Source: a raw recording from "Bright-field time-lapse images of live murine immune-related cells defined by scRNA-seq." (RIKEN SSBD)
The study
Single live mouse cells were filmed, then isolated by an automated cell picker and profiled by single-cell RNA sequencing, which gave each cell its type. One set covers three cell lines (T cell, leukemia, hematopoietic progenitor), the other primary blood CD4+ T, CD8+ T and B cells.

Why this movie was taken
It is one of many recordings pairing a live cell's images with its sequencing-defined type. This cell was assigned to the leukemia line; the lines were imaged as a mixture (inferred from the file name). Greyscale bright field, one focal plane, 20x objective on an inverted microscope; no label or reporter, and brightness depends on optical contrast and focus. Single panel, 30 frames, 1 min apart, 0 to 29 min. The 32 x 32 µm crop was enlarged 4x to 400 x 400 pixels (0.08 µm per pixel as shown), so fine detail is limited. Contrast is fixed; no frames were dropped or averaged. The crop appears re-centred on the cell in each frame (inferred), so travel across the dish cannot be read. No treatment, stimulus or control is recorded; medium, temperature and substrate are unknown. The recording was not chosen for any event.

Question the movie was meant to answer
No specific one is stated; what do this cell's outline, shape and internal texture look like over 29 min, and do they change?

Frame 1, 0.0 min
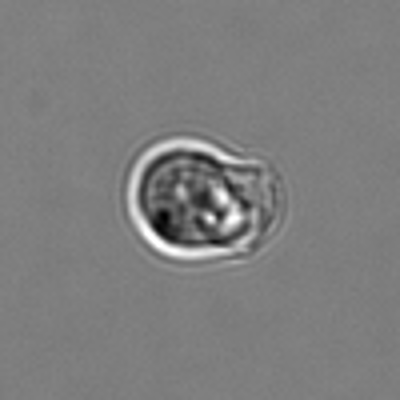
This is a single living mouse leukemia cell, a transformed blood cell assigned to its line by the sequencing that followed filming. Cells of this kind usually carry a large nucleus in a thin shell of cytoplasm packed with mitochondria, vesicles and granules. An actomyosin cortex under the membrane pulls the cell toward a sphere. Where actin polymerises against the membrane, a thin lamella spreads; where the cortex weakens or detaches, internal pressure pushes out a bleb. With no stimulus recorded, the film can probe only how far this cell reshapes itself and rearranges its contents over 29 min.

At the start the cell is intact and polarised. Its rounded body, roughly 9–10 µm across, keeps a sharp refractile edge, as expected of a thick, intact cell. On one side it extends a broad, low-contrast protrusion two to three micrometres long, which must be thin and largely free of organelles. Its flat, wide form suggests an actin-driven lamella, though a single frame cannot exclude a bleb. Bright refractile bodies, probably vesicles, granules or lipid droplets, cluster in the body beside the base of the protrusion. A dark body nearly 2 µm across, probably another vesicle, droplet or granule cluster, sits against the margin on the far side. The texture between them is finer and may mark the nucleus, whose boundary cannot be resolved without a label.

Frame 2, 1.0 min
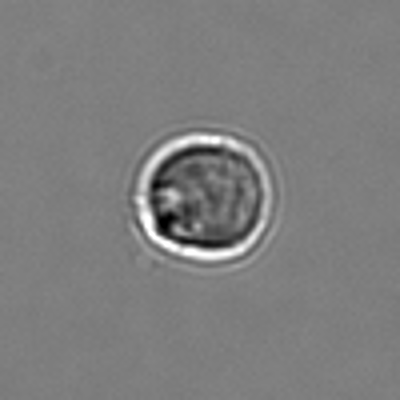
The cell has withdrawn its protrusion and rounded up within a minute, so the polarised shape was short-lived. A nearly circular, continuous refractile edge now encloses a body about 9–10 µm across, with only a tiny nub at the margin opposite the old protrusion. Actomyosin contraction of the cortex probably drew the thin cytoplasm back, at 2 to 3 µm per minute or faster. Either a collapsing lamella or a retracting bleb could move that fast, so the nature of the protrusion stays open.

The contents have changed only in part. The bright refractile bodies have gone from the former protrusion side, which is now finely textured, and smaller bright ones sit near the nub. The dark body, however, is still close to where it was, at the margin away from the old protrusion, shifted by no more than about 1.5 µm. A large roll of the whole cell should have carried it off too, so the bright bodies more likely moved within the cytoplasm as the cortex contracted, or left the focal plane. Partial rolling is not excluded and might hide a protrusion above or below the focal plane, so retraction is likely but not proven.

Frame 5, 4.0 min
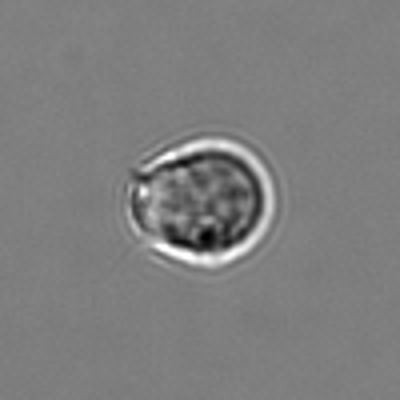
The cell has polarised again, pushing out a new front from the side that carried the tiny nub at 1 min, opposite the first protrusion. A true reversal is more likely than the old front being rolled round, because the dark body had stayed on this side since the start and the front appeared only after the cell had rounded. The margin there became narrow and ragged by 2 min, a thin frill edged a rounder body at 3 min, and by 4 min the body tapers into a smooth, low-contrast cap about 5 µm wide. The uneven frill suggests actin-driven ruffles, while the smooth cap could be a pseudopod or a bleb, so both modes may contribute.

Cytoplasm now appears to fill the base of the cap, with one bright granule near its edge. The dark body, probably a vesicle or granule cluster, has slid along the margin by about 3 µm, from beside this front to the flank, as flow or partial rolling would produce. The opposite side stays smoothly rounded, so remodelling is confined to one pole.

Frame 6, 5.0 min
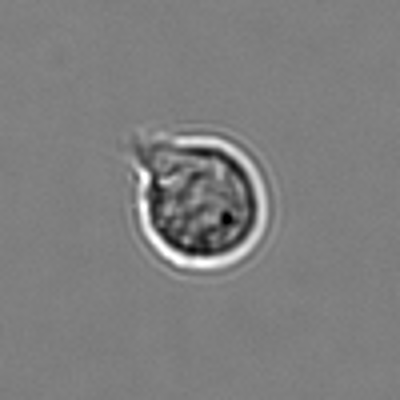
The cell has pulled in the smooth cap and concentrated its protrusive activity at a smaller site about an eighth of the way round the margin. The body is close to circular again, about 10 µm across, and a sharp refractile edge has replaced most of the old front. Only a gap about 3 µm wide opens into a faint, frayed protrusion with a dark streak along one side. That ragged, thin form suggests actin ruffles or a folding lamella more than a pressure-driven bleb, though a collapsing cap could also wrinkle this way.

The dark body moved about 2 µm off the flank toward the rear and now looks compact, so it is probably a single droplet or vesicle rather than a granule cluster. It and the protrusion shifted around the cell in opposite directions, so simple rotation in the image plane cannot explain both. Internal flow, rolling out of plane, or a new protrusion site remain possible. Streaks lie at the protrusion's base, perhaps organelles or membrane folds, although finer texture may partly reflect focus.

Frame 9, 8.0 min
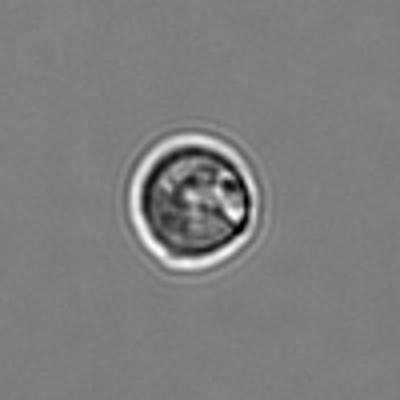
The cell has ended this round of protrusion and returned to a nearly closed sphere, in steps. At 6 min the frayed protrusion had shortened into a blunt, irregular pole, drawing the body into a teardrop. By 7 min only a dark nub about 1 µm wide remained, and at 8 min a continuous refractile edge seals that site. This gradual withdrawal through a puckered remnant fits actomyosin reeling in a folded lamella, though a shrinking bleb neck could look similar.

The interior changed just as much. A bright arc about 3–4 µm long crossed the body at 7 min, and by 8 min a bright patch beside a dark body lies against the flank opposite the lost protrusion, where the outline is slightly angular. These could be a membrane fold or ruffle above or below the body, or a vacuole edge. If it is a ruffle, protrusion has moved out of view rather than stopped. Rolling would explain its shift, but minute-spaced frames cannot confirm that the structures are the same.

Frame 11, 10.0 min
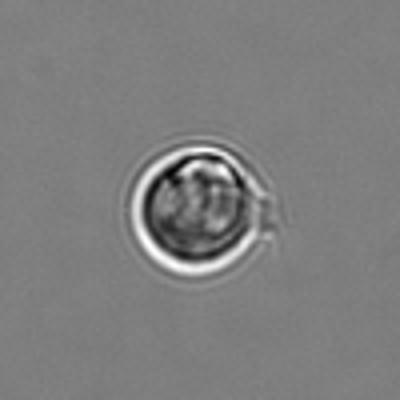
The cell resumes protruding after a pause of no more than about a minute, so the near-sphere at 8 min was a brief lull, or its protrusion was hidden out of plane. The new site is the flank that held the bright patch, which favours the earlier idea of a ruffle or fold there, though a vacuole is not excluded. By 9 min the body tapered into a narrow spike 2–3 µm long; at 10 min a faint, frayed protrusion about 3–4 µm wide at its base replaces it. Actin probably drives this thin, ragged form: a lamella seen edge-on and then face-on, or a spike that spread, would look like this, whereas a simple bleb should be smooth and rounded.

The dark bodies at the spike's base are no longer distinct there, and a bright crescent about 4 µm long now lies under the neighbouring flank, perhaps a fold or vacuole. Rolling or internal flow could explain both, while the opposite side stays smoothly rounded.

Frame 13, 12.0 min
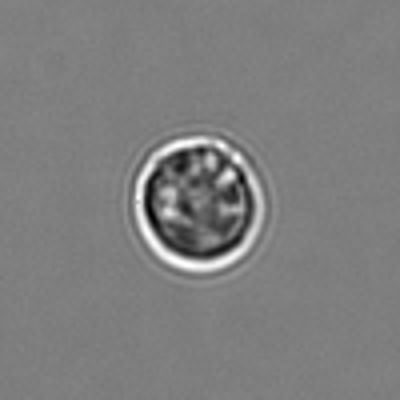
The cell has pulled in the frayed protrusion within a minute, bulged briefly elsewhere, and rounded up again. At 11 min a shallow, low-contrast cap about 4 µm wide rose about a quarter-turn away, on the flank where the bright crescent had lain, while a tiny nub marked the opposite margin. This is the second time a bright internal feature has preceded protrusion at the same flank, which strengthens the idea that these features are folds or ruffles partly overlying the body. Rolling that carried the old protrusion round could also produce this sequence.

By 12 min a continuous refractile edge encloses the cell, probably restored by cortical contraction. Its outline remains slightly angular, with small beads near the former cap that may be folded membrane left by retraction. Bright and dark patches about 1 µm across now lie mostly around the periphery, perhaps vesicles and granules redistributed by flow or rolling, although a focus shift could also coarsen this texture.

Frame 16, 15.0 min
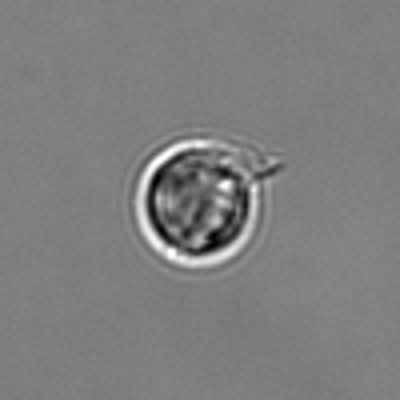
The cell has begun another round of protrusion, and its active site travels around the margin in one direction. At 13 min it tapered toward a small nub, with a dark body 1–2 µm long just inside. A minute later a shallow, low-contrast cap had formed about a quarter-turn away, and by 15 min the activity lies farther round as a frayed frill ending in a dark, thin spike about 3 µm long. A dark feature lay beside both the nub and the cap, so the cell may be turning and carrying the front with it. Alternatively, a protrusive zone could migrate along the cortex, as actin waves do in other cells, with organelles following.

This frayed form with a dark streak recalls the 5-min protrusion and favours a thin actin sheet seen partly edge-on over a simple bleb. The rest of the body stays rounded and sharply edged, so the remodelling remains local.

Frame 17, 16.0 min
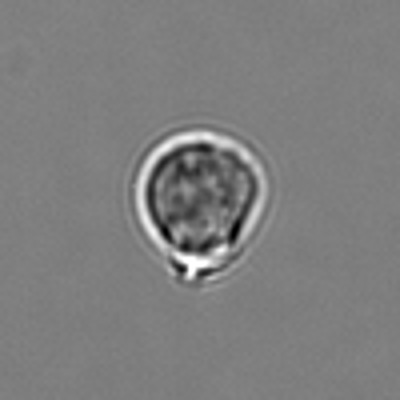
The cell has withdrawn its frayed spike within a minute and gathered a new cap about a third of the way round the margin, tapering the body toward it. A bright bead already marked the margin close to this site at 15 min, much as a tiny nub at 1 min preceded the second front. This weakens the idea that one protrusion was simply travelling or being carried around, and favours new protrusion from a local remnant or fold, unless the bead is unrelated.

The cap is about 5 µm wide and 2 µm deep. Unlike the earlier faint frills, it refracts strongly: a bright band separates it from the body and sends a short spur through its dark rim. Probably a compact, pleated ruffle produces this, though a bleb with a constricted base, lying partly out of focus, could look similar. Bright granules have disappeared from the former front, and the body looks more evenly textured, so rolling or internal flow probably accompanied the switch.

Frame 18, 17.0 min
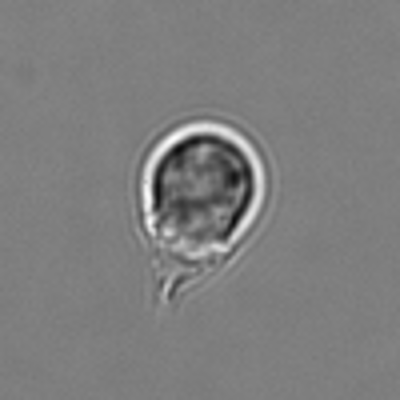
The cell has kept the same active site and drawn its compact cap out into a longer, thinner protrusion, where many earlier fronts were withdrawn or replaced within a minute. The strongly refracting band and spur have given way to a faint, tapering sheet about 4 µm long and 6 µm wide at its base, ending in a curved streak. This supports the pleated-ruffle reading and weakens the bleb: actin growth probably unfolded the stored membrane, leaving the streak as a remaining fold or edge. A tail stretched from an attached point is less likely, because the tip advanced about 3 µm while the rounded body shifted only about 0.5 µm against the fixed background of the field.

The thick body now ends in an irregular boundary at the sheet's base, with a bright granule at one corner, while a dark body 1–1.5 µm across has appeared near the opposite flank. The sheet itself seems nearly organelle-free. The far side has smoothed into a dome, consistent with a contractile cortex there, though rolling could contribute.

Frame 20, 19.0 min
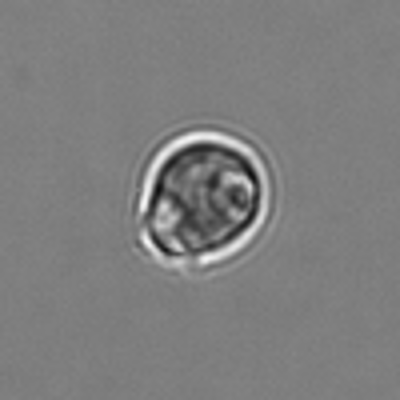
The cell has kept the same active pole since 16 min, its longest-held site so far, but changed the protrusion from a thin sheet to a thick lobe before largely merging it with the body. By 18 min a blunt, dark-rimmed lobe about 3 µm long replaced the sheet, with a sharp shoulder on one side and bright cytoplasm running into its base. Cytoplasm may have been pushed into it under pressure, as in a bleb or pseudopod, or the sheet may have recoiled into a thicker stub. Bleb-like behaviour therefore remains possible here.

By 19 min only a shallow cap about 5 µm wide remains, with breaks in the refractile edge at both ends, probably folds or a former neck. The lobe's end came back by about 3 µm while the rounded body moved only about 0.5 µm against the fixed background, so the cell drew the lobe in, probably by cortical contraction, rather than flowing forward into it. Near the opposite flank, a bright arc first seen at 18 min now partly encircles a dark body, perhaps a vacuole or overlying fold, though focus could exaggerate it.

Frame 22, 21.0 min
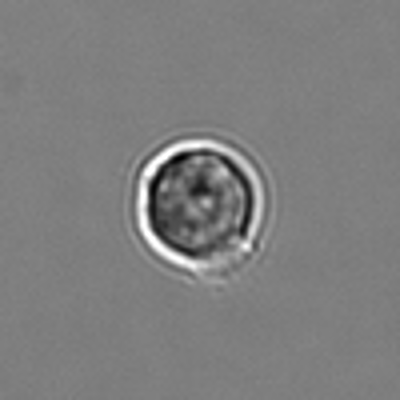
The cell has spread its protrusive activity along the margin, then narrowed it to a new site, ending the run at one pole that began at 16 min. By 20 min a frayed frill 8–9 µm across had replaced the shallow cap, with bright beads, probably folded membrane, at its base and faint ripples beyond one end. A minute later the cell has restored a sharp edge over most of that stretch, keeping only a thin, ragged protrusion about 4–5 µm wide on the side where the ripples lay. Actin ruffling advancing at one end while the cortex contracts at the other would fit this; a simple bleb would not.

If the dark body near the opposite flank is the same one throughout, it moved inward and around the cell in the same direction as the protrusion, so partial rotation could also explain the shift. The bright arc around it was gone by 20 min, which favours a transient fold or focus effect over a lasting vacuole.

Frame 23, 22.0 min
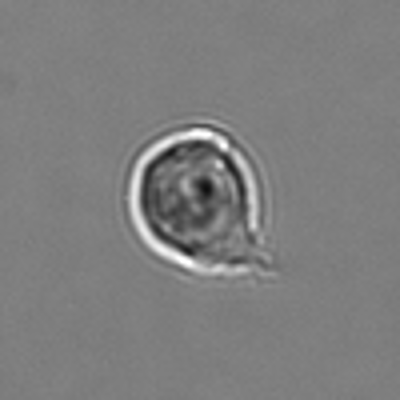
The cell has kept its active site and drawn the ragged protrusion out into a tapered extension, turning the rounded body into a teardrop. The tip lies toward the end of the front where a bright bead marked the margin at 21 min, and it now splits into two or three fine streaks about 2 µm long. As at 17 min, stored folds probably unfolded into a longer actin-based process, but a tail stretched from an attachment point would look similar.

Low-contrast cytoplasm fills the taper behind the streaks, so this is more than a thin sheet. The dark body now looks compact and rounder, and lies about 1 µm farther from the rear, in the direction of the taper; contents may be flowing toward it as the rear cortex contracts, although focus and slight rolling could contribute. About a quarter-turn away, a small step has appeared in the refractile edge, probably a minor fold.

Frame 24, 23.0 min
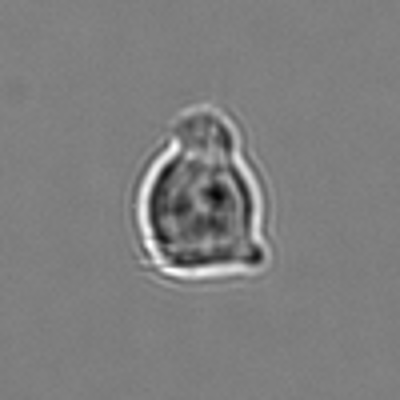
The cell has opened a second front while withdrawing the first, so two protrusions now coexist about a third of the way round the margin from each other. The tapered extension and its streaks have shrunk to a dark knob about 1.5 µm across, probably folded membrane and cortex reeled in by actomyosin, or a recoiled tail. A lobe about 5 µm wide and 4 µm long has emerged beside the small step seen at 22 min, so that step was probably an early sign of protrusion or a weak spot in the cortex, not just a minor fold.

The lobe's rounded outline, narrowed neck and faintly textured cytoplasm suggest pressure-driven blebbing more than the frayed fronts did, but its faint edge on one side leaves an actin-driven pseudopod possible. The compact dark body has moved only about 1 µm, which argues against a large roll and favours genuinely new protrusion. The margin beside the knob has flattened, perhaps under cortical tension or local adhesion.

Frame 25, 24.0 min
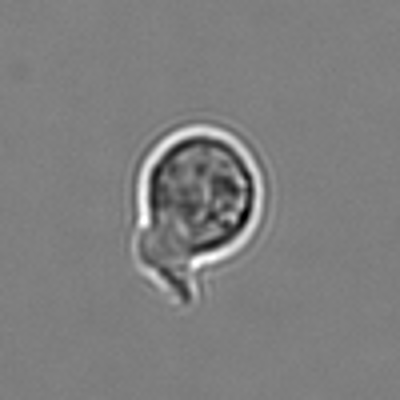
The cell has withdrawn both coexisting fronts within a minute and gathered its protrusion into one new site, on the side roughly opposite the lobe. Fine breaks already frayed the refractile edge close to this site at 23 min, so another small irregularity preceded a front, as at 1, 15 and 22 min. Small folds or weak cortical spots may therefore seed these protrusions, though rolling could have brought an existing one into view.

The new front combines two forms: a smooth, low-contrast cap opens through a gap about 5 µm wide and narrows into a curved, dark spike about 3 µm long. The spike is probably a folded actin sheet seen edge-on, while the cap's swollen edge suggests pressure also contributes. A tethered tail is unlikely, because the body moved less than 1 µm against the fixed background, and not away from the spike. Elsewhere the cortex has rounded, erasing the flattened margin. The compact dark body has given way to a more diffuse patch nearby, and bright beads line the adjacent flank; organelle movement, a slight roll or focus could explain both.

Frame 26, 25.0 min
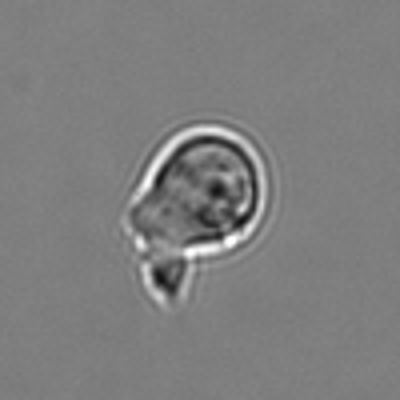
The cell has separated its mixed front into two neighbouring protrusions, now about a seventh of the way round the margin from each other, its second episode of coexisting fronts after 23 min. The smooth cap has shifted about 3 µm along the margin into a blunt lobe. Finely textured, low-contrast cytoplasm fills the lobe, and the flank beside it has straightened, so cytoplasm is probably flowing into a pseudopod or bleb while the cortex contracts.

The thin spike persisted but broadened into a dark-cored wedge about 3–4 µm wide and 4 µm long, joined to the body by a low-contrast neck. A folded actin sheet opening or turning could widen like this, as could cytoplasm entering a tethered tail; partial rolling is possible too. Bright beads between the two and along the flattened adjacent margin are probably folds or cortex under tension.

The dark body is compact again almost where the diffuse patch lay, which suggests that its blurring at 24 min was a focus or small depth change rather than true dispersal.

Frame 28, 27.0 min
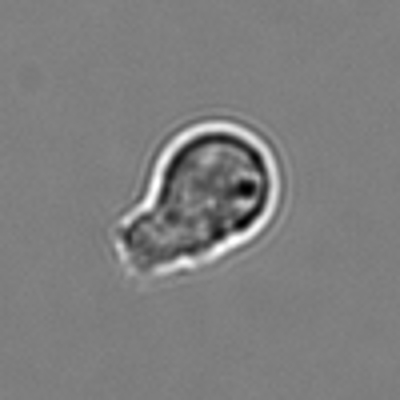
The cell has merged its two neighbouring protrusions into one thick, cytoplasm-filled lobe, giving it a clear long axis for at least two minutes. By 26 min a smooth, continuously edged lobe 5–6 µm wide lies where the wedge had been. Cytoplasm probably filled the wedge as the blunt lobe was drawn in or absorbed. By 27 min the lobe points about 30° back toward the former blunt lobe and ends in a flattened, broken edge. The smooth stage suggests pressure-driven filling; the ragged end suggests renewed actin ruffling or an attached margin, so a hybrid pseudopod fits better than either mode alone. A tail is unlikely, because the rounded body stayed within about 0.5 µm of its place against the fixed background while the lobe swung and lengthened.

Granular texture now reaches well into the lobe, so organelles probably entered it. The compact dark body moved the other way, about 1.5 µm closer to the rounded end, so the contents did not all flow forward together; slight rolling or local flow could explain this.

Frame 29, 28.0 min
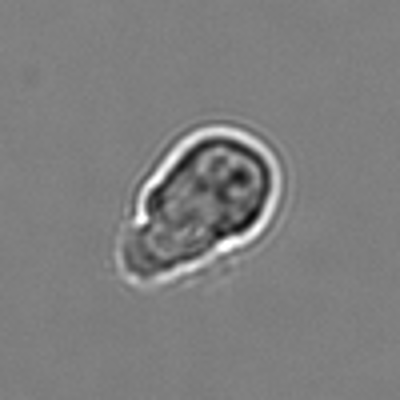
The cell has kept its long axis for a third minute and renewed the lobe's front. The broken, flattened end has become a smooth, faint-edged cap, with a clear zone 2–3 µm deep ahead of a rounded front of granular cytoplasm. Organelles are probably held back there by a dense actin meshwork, as in a pseudopod, or by the old cortex beneath a fresh bleb. The smooth edge makes pressure-driven expansion more likely than at 27 min, but it does not settle the mode.

The thick body has extended toward the front without leaving its place: one shoulder advanced 1–1.5 µm and its flank straightened, while the rounded end stayed where it was against the fixed background. Cytoplasm is probably flowing into the lobe's base as the cortex contracts, leaving bright folds or a constriction where the body meets the lobe. Faint ripples beside one flank suggest a thin ruffle there.

The dark body shifted only 1–1.5 µm, arguing against a large roll. Smaller dark spots now visible around it may be vesicles, though focus could reveal them.

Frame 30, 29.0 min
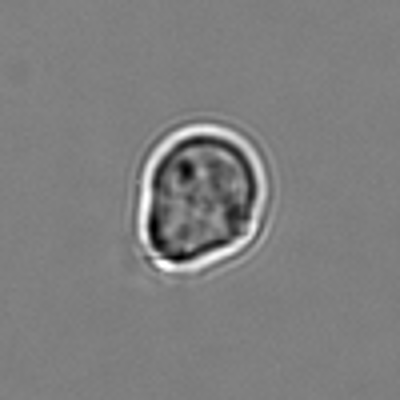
The cell has lost its long axis within a minute, ending the film as a rounded but still angular body. Its length fell from about 16 to 13 µm as a continuous refractile edge replaced the cap and constriction. The lobe's end withdrew by about 4 µm while the rounded body moved only about 0.7 µm toward it against the fixed background, so cortical contraction probably pulled the lobe in, with at most a small forward flow of the body. A bright, thickened bead with a fine break marks the side where the lobe stood, probably folded membrane left by retraction, and a faint smudge beyond it may be a thin remnant still extended. The flank beside it remains flattened, perhaps under cortical tension.

The compact dark body, if it is the same one, now lies 3–4 µm away, across the rounded end. That is a larger shift than in recent minutes, so internal flow or rolling probably accompanied the collapse.

Over 29 min this cell repeatedly protruded and rounded up without visible rupture, consistent with a live, active cortex, yet its body stayed within about 2.5 µm of where it began. Smooth and ragged fronts both recurred, so bright field alone cannot assign one mechanism.

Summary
This leukemia cell behaves as a contractile, pressurised body that repeatedly breaks its own symmetry without going anywhere. Its cortex, probably actomyosin, holds a body 9–10 µm across, while local actin growth or cortical weakness probably pushes out protrusions that are then drawn back.

It began with a broad, thin protrusion (0 min), rounded up by 1 min, formed an opposite cap by 4 min, and was nearly spherical at 8 min. Ragged and smooth fronts then replaced one another at changing sites (9–15 min). One pole stayed active from 16 to 19 min, passing from pleated cap to thin sheet to thick lobe. A frill spread along the margin at 20 min, and two fronts coexisted at 23 and 25 min. Those at 25 min merged into a cytoplasm-filled lobe, giving a long axis from 26 to 28 min that collapsed by 29 min. Refractile organelles shifted repeatedly, through flow, rolling or both. The refractile edge opened only where protrusions formed, with no visible rupture.

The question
The movie answers the descriptive question clearly for outline and shape, and partly for texture. The cell alternates between a near-circle (1, 8, 12 min) and polarised forms: broad protrusion (0 min), frayed frill (10 min), tapering sheet (17 min), cap with spike (24 min) and elongated lobe (26–28 min). Most change occurs within one to three minutes at one or two places, while the remaining cortex stays smoothly rounded. Elongation grew with time: the length-to-width ratio stayed below about 1.25 until 16 min and reached 1.5 at 27–28 min. The interior keeps a mixture of granules and dark bodies, but their arrangement changes, and focus or rolling may contribute. Judged against the faint fixed background of the field, the cell stayed within about 2.5 µm of its starting place, barring stage error. Mechanism and nuclear position remain unresolved. Two other leukemia cells in the set also reshaped from minute to minute, but one of them travelled tens of micrometres, so this cell's stationary behaviour is not a fixed trait of the line.

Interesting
1. Small nubs, beads, steps or breaks preceded nearby fronts (1, 15, 22, 23 min). Over the ten switches to a new site, the edge there was already more irregular one minute earlier than at about three-quarters of other positions, where half is expected by chance. Stored folds or weak cortical spots may seed protrusion; in Dictyostelium, cell geometry alone helps predict where blebs form (PMC5532237). Confidence is moderate, since front positions were judged by eye and a small front already under way would look the same. Filming membrane, F-actin and myosin every few seconds, and scoring beads that produce no front, would test this.

2. Smooth and ragged forms succeeded one another within single episodes (16–19, 24–28 min). The cell may combine pressure and actin growth. Primary T cells short of Arp2/3 exchange lamellipodia for blebs that expand in about 19 s and retract in about 32 s (PMC7028084). If blebs here are as fast, each would fit between two frames, and a site active for several minutes needs repeated blebs or a pseudopod. The shape changes are certain; the mechanism is not. Actin imaging with Arp2/3 or myosin inhibition would separate the two.

3. Fronts pointed in all directions until 15 min, but most of those from 16 min on lay on one side (16–20 and 24–28 min), despite others elsewhere at 21–23 min. A tail trailing behind a departing body does not fit, because the body hardly moved and its small net shift was toward that side. In the travelling leukemia cell, by contrast, a lasting knob lay opposite to the direction of travel, as a tail should. Emerging polarity without enough grip to crawl is therefore likely, with moderate confidence, since rotation and attachment are unseen. Longer tracking with adhesion imaging and polarity markers would test this.

